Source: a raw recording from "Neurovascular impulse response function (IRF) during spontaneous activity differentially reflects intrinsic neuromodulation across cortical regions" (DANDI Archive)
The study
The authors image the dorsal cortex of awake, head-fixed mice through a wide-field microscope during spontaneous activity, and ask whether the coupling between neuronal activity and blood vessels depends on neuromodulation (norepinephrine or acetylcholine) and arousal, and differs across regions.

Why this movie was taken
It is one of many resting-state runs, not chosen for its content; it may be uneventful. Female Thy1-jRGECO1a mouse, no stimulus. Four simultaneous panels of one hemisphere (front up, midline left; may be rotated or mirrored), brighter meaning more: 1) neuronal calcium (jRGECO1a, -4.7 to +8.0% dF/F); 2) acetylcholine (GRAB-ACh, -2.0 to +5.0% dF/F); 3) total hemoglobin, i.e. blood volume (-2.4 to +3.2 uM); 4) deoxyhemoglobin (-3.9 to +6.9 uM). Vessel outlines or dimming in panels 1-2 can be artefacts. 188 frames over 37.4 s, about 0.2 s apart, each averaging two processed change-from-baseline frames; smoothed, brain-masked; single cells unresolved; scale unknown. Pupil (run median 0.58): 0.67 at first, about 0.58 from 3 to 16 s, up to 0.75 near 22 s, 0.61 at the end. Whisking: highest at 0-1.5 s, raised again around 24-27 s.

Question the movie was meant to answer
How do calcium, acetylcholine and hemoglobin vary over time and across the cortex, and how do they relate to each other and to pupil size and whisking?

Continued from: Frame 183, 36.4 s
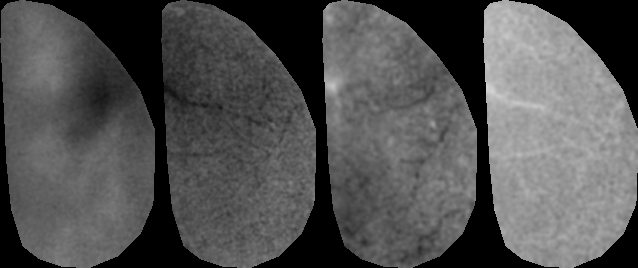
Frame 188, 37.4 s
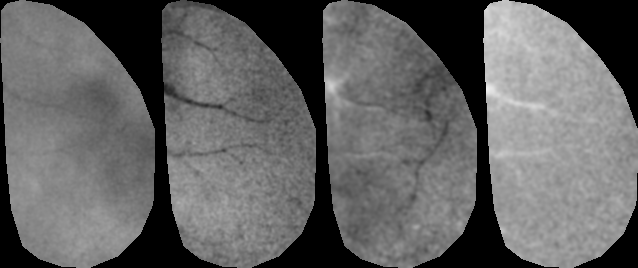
The cortex ends the run short of oxygen, as its neurons pass from sharply regional firing to a nearly uniform, quieter state. Deoxyhemoglobin stays well above baseline, highest frontally and in the veins, but has stopped climbing since 36.6 s. Total hemoglobin is recovering over the last 0.8 s, most clearly in posterior cortex, while frontolateral blood volume and the lateral trunk remain depleted. The veins fill no more than the tissue around them, so this looks like inflow beginning to return rather than blood pooling in veins. This high, 6-7 s after the 30.6 s peak, fits vasomotion, but the oxygen reversal itself was not recorded.

A lateral-posterior strip of neurons fires at 36.6 s. Central and posterior cells follow at 36.8 s, opposite a silent frontolateral band, and the contrast largely dissolves by 37.0 s.

The acetylcholine signal plunges frontomedially at 36.6 s, then rises above baseline everywhere by 37.0 s, most in central and posterior cortex, in a period of slightly raised whisking. Calcium flattens with that rise, again suggesting cholinergic desynchronization. The plunge is too abrupt for normal sensor decay and coincides with a drop in central calcium, so crosstalk or another measurement error may contribute. Lag to blood remains unresolved for these last bursts.

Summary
Cortical neurons use oxygen, arterioles adjust its supply, and neuromodulators such as acetylcholine can influence both. The run opened aroused, with posteromedial neurons active and acetylcholine high; blood volume rose there by 0.8–1.2 s and oxygenated blood reached the veins. From 3 to 16 s, with a narrow pupil, lateral and frontolateral neurons alternated between bursts and silence within about a second, while deoxyhemoglobin swung roughly every 6 s across the hemisphere. Brief acetylcholine pulses came with posteromedial firing at 5.6 s and, as arousal rose, more strongly at 16.8, 18.8, 20.0 and 26.0 s. The main oxygenated phases (near 1.4, 7, 21, 28 and 33.6 s) followed such pulses, or the acetylcholine rise at 32.2 s, by about one to two seconds. Blood volume collapsed after each of two pupil peaks, at 21–22.5 and 28–30 s, and oxygen troughs followed at 23.4 and 30.6 s. Frontolateral supply recovered first from the earlier collapse, where neurons had just fired. The run ended poor in oxygen, with blood volume starting to return.

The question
Partly. Calcium was fastest and most regional, acetylcholine broader, and deoxyhemoglobin nearly uniform outside veins, opposing total hemoglobin with a delay of about 0.6 s. Posteromedial calcium was the best local predictor of blood, leading blood volume there by 0.8 s (correlation about 0.6) and deoxyhemoglobin by 1.0 s (about -0.6). With the hemisphere-wide change removed, every region's blood volume followed its own calcium by roughly one to one and a half seconds, so lateral coupling at 7–8 s was masked more than absent. Posteromedial calcium rose and fell with acetylcholine (about 0.8). Over 1.5 s averages, acetylcholine followed both whisking and pupil (each about 0.6) and posteromedial calcium followed whisking (0.8), while lateral and frontolateral calcium followed neither. Blood fell near the pupil peak (22.4 s). One short run cannot separate causes: norepinephrine was unmeasured, and absorption, crosstalk and movement affect acetylcholine.

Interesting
1. Deoxyhemoglobin had a clear rhythm near 0.16 cycles per second, yet most lows followed posteromedial calcium and acetylcholine pulses, and two lows near 25.4 and 28 s were only 2.6 s apart. The rhythm may be paced by small arousal events rather than by free-running vasomotion. I am moderately confident: two other runs of this mouse lacked the same single rhythm, but the posteromedial lead over local blood recurred in both and in another mouse. Longer recordings with blood pressure and respiration, and cholinergic silencing, would test it.

2. Lateral neurons alternated between deep silence and rebound bursts, repeatedly together with frontomedial cells (7.2, about 11 and 36.2 s), and lateral or frontal calcium often subsided as acetylcholine rose. Linked sensory-motor areas may share down-state-like pauses that acetylcholine interrupts. I am confident of the alternation, less of the mechanism. The lateral acetylcholine signal copied lateral calcium without delay here and in the three other movies compared, so crosstalk from jRGECO1a, reported for such systems [PMC11177117], is likely. Electrophysiology and a ligand-insensitive sensor would test it.

3. The midline veins and a posteromedial tributary lost total hemoglobin from about 18.6 s, as acetylcholine surged and the pupil widened, and stayed depleted until about 24 s. Veins may be squeezed or drained during arousal as well as arteries constricting. Confidence is low to moderate, since movement probably contributes, especially at 20.0 s. Two-photon diameters of both vessel types with norepinephrine imaging and adrenergic blockade would distinguish these.

